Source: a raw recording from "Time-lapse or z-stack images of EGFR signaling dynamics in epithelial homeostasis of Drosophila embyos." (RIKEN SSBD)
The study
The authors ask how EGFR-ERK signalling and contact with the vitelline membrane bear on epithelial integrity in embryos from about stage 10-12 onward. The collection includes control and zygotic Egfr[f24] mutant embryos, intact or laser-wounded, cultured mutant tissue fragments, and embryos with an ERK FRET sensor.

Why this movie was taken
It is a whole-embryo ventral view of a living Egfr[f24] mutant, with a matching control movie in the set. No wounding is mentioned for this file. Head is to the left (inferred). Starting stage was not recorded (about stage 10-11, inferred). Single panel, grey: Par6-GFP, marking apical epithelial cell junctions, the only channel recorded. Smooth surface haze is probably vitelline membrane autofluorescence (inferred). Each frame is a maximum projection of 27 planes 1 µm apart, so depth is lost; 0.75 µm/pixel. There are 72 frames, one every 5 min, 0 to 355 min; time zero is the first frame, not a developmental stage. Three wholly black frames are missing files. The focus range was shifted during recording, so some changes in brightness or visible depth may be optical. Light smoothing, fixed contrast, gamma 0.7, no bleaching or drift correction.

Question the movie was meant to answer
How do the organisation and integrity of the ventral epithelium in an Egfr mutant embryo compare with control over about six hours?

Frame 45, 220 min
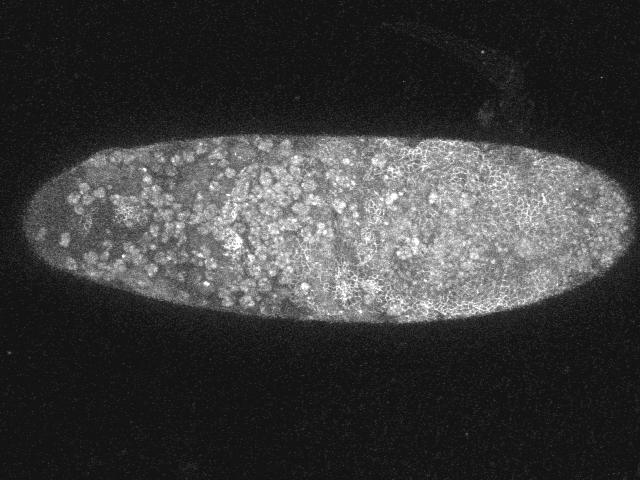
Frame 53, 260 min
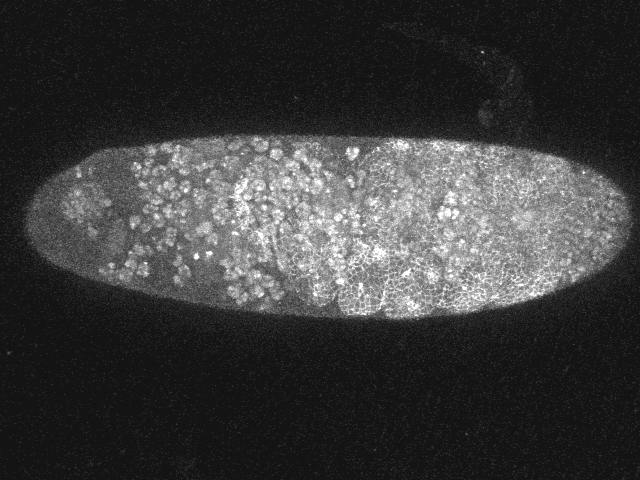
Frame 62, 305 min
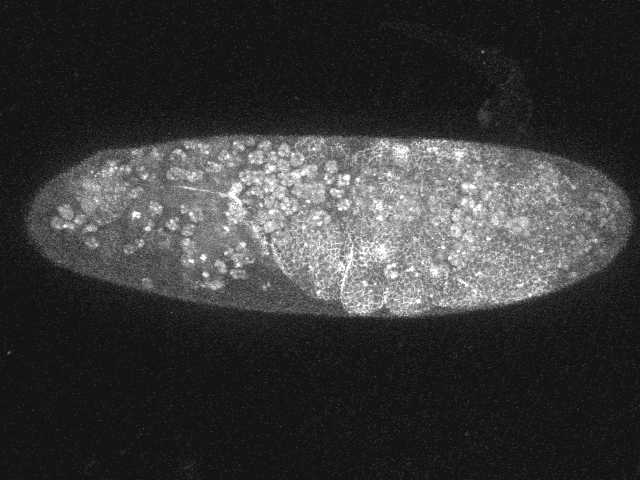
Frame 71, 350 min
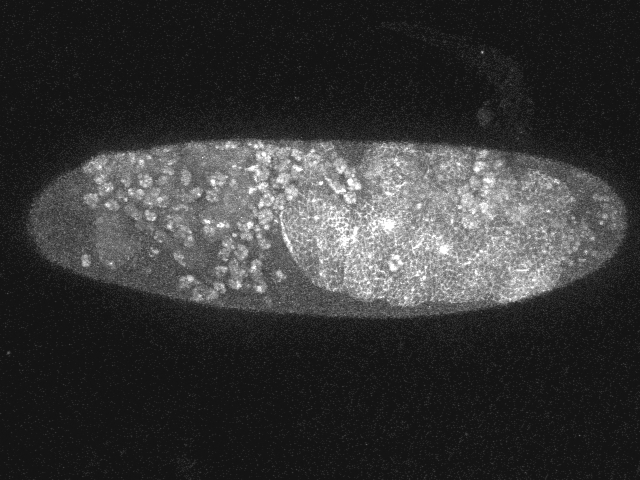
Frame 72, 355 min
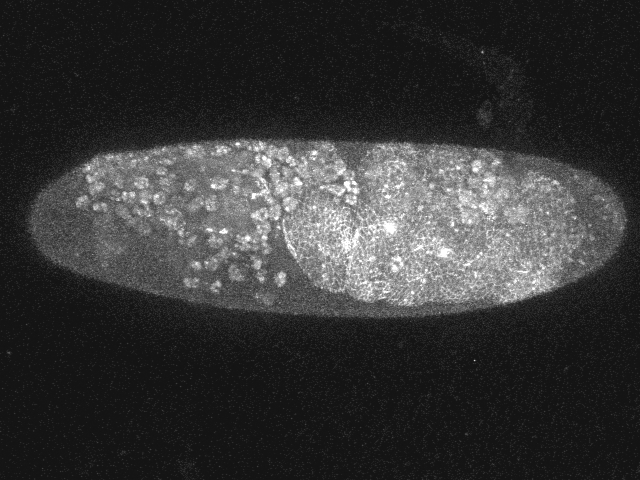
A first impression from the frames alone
Bilateral, segment-spaced Par6-rich foci appear on the ventral face and may be lateral structures drawn ventrally. Seen: star-like Par6-rich foci persist in the continuous trunk mesh. At about 300-310 min two lie along one flank and two along the other. Each pair is spaced about one lobe (roughly 40 µm, read from contact sheets), and outlines converge on at least one focus. The notes use bright spots only as tracking landmarks. Inference: repetition on both sides suggests patterned organs, such as tracheal pits or their closing openings, rather than random contraction scars. If so, lateral epidermis now covers the ventral face after ventral ectoderm was lost, which would explain why the mesh looks repaired. Alternatives are constricted scars where dying cells left, or knots inherited from 220-250 min.

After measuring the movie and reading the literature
Paired bright spots may mark leg precursors
In one fly embryo lacking EGF receptor, whose head skin had collapsed, four bright junction-rich spots (two per side) appeared in the surviving body skin; they resemble six spots in one normal embryo and may be leg precursors rather than breathing-tube openings or scars, but no identity marker was imaged.

What cannot be tested comes first: no marker for leg or trachea, no raw planes, and one mutant embryo. Two checks went against my reading: a T1 focus is missing, and a supposed shared patch shape failed measurement.

What is seen: the skin of this Egfr mutant collapses from the head backward, but a coherent trunk sheet survives. From about 255-265 min four Par6-rich foci are visible in it, two on each flank, 41-48 µm apart along a flank and offset alike across it. Three of four last to the end; U2 is lost after frame 66. Against random mesh, L1 stands out in 9 of 10 frames and L2 in 7 of 10. Against edge-matched sites U1 stands out in 6 of 6 but U2 in only 2 of 6. In a persistence ranking including edges, L1 is 15th of 65 and L2 lower. The observation holds, but contrast is modest and the pattern carries it.

The one control embryo has six foci, three per flank, in three anterior trunk segments, with overlapping size and spacing and little contrast one to four segments further back. Leg primordia are restricted to thoracic segments (PMC6162442). I therefore favour leg primordia at 0.60, an inference for these four foci only. Fold ends, scars, tracheal remnants and chance share the rest. Tracheal pits come in ten pairs and form hours earlier.

The proposal that lateral skin was drawn ventrally is partly supported. The foci start at 74 and 87 degrees of left-right separation, against 89 and 95 in control. One pair then closes from 81 to 58 µm by frame 72 and the other from 94 to 74 µm by frame 66, more in angle than the one control pair followed. Why they converge is untested, and body roll or detachment may contribute.

Could processing produce this? Averaging alone cannot: the lower foci are visible in single frames. Maximum projection could make a fold or stacked cells look like a focus, and unrecorded focus shifts could alter onset and brightness; the black frames (15, 17, 20) lie earlier. The same projection in the control yields foci too, so their resemblance does not remove this risk.

The source paper (PMC10108703) reports collapse and retained thoracic epithelium; the passages read do not mention foci. What is left as new is small: probable leg primordia persisting in one Egfr mutant, somewhat unexpected because EGFR is credited with promoting leg fate. Dll or esg staining with raw stacks in several mutants would decide.

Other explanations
Inner ends of segmental grooves or folds of the buckling sheet (0.14): for, both lower foci lie near the rear of a lobe and the sheet is folding. Against, compact rather than linear, and control foci lie just ahead of a groove line without joining it. Raw planes are needed.

Constriction scars where dying cells left (0.13): for, extrusion occurs in the same sheet, with a bright rosette near (397,265) at frame 71. Against, 2-and-2 arrangement with matched spacing, persistence of an hour or more, counterparts in an undamaged control. The chance of such pairing could not be quantified.

Tracheal pits or spiracular remnants (first reader; 0.07): for, segmental and bilateral. Against, ten pairs of placodes form at stage 10-11 (PMC8803062), near salivary placode stage (0-60 min here), whereas these appear at about 255 min, two per flank. Late closing openings were not tested with a marker.

Stuck extruded cells, chance bright mesh or projection overlap (0.06): U2 and, in some frames, L2 do not exceed background. Against, constant spacing over an hour.

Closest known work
Nearest for the biology: PMC6162442 (opened, review, passages only). Leg and wing primordia are distinct groups in thoracic segments of late embryos; EGFR represses Dll ventrally and promotes ventral (leg) fate, citing Kubota 2000 (not read; not found in PMC). Same: thoracic restriction. Left as new: live Par6-GFP foci at these places in one Egfr mutant, if they are leg primordia.
Nearest for the data: PMC10108703 (opened): same movies; collapse and retained thoracic epithelium; foci not mentioned in the passages read.
PMC2891808 (opened, passages only): Dll and esg in ventral primordia at stage 14; other genes mutated.
PMC8803062 (opened in a check, passages only): ten pairs of tracheal placodes; bears on the tracheal rival.
PMC6231689, PMC5332939, PMC8365472 (opened, passages only): EGFR and survival, EGF review, leg genes; no matching foci found.
PMC6707767 (not opened; abstract only): tracheal background.

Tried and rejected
Back-tracking before frame 51: the tracker follows ordinary mesh or the edge, so no origin was assigned.
Ranking by single-frame contrast or persistence with edges included: lower foci not exceptional.
Chance-pairing of interior maxima: did not recover L2, so uninformative.
Patch asymmetry as a shared feature of mutant and control: failed.
Kymographs for segment identity: one groove, about x=325 to 348, suggests T2/T3; continuity poor elsewhere.
Search for T1 and A1 foci: nothing consistent.
Literature on Egfr-mutant leg primordia or Par6 enrichment there: none found.

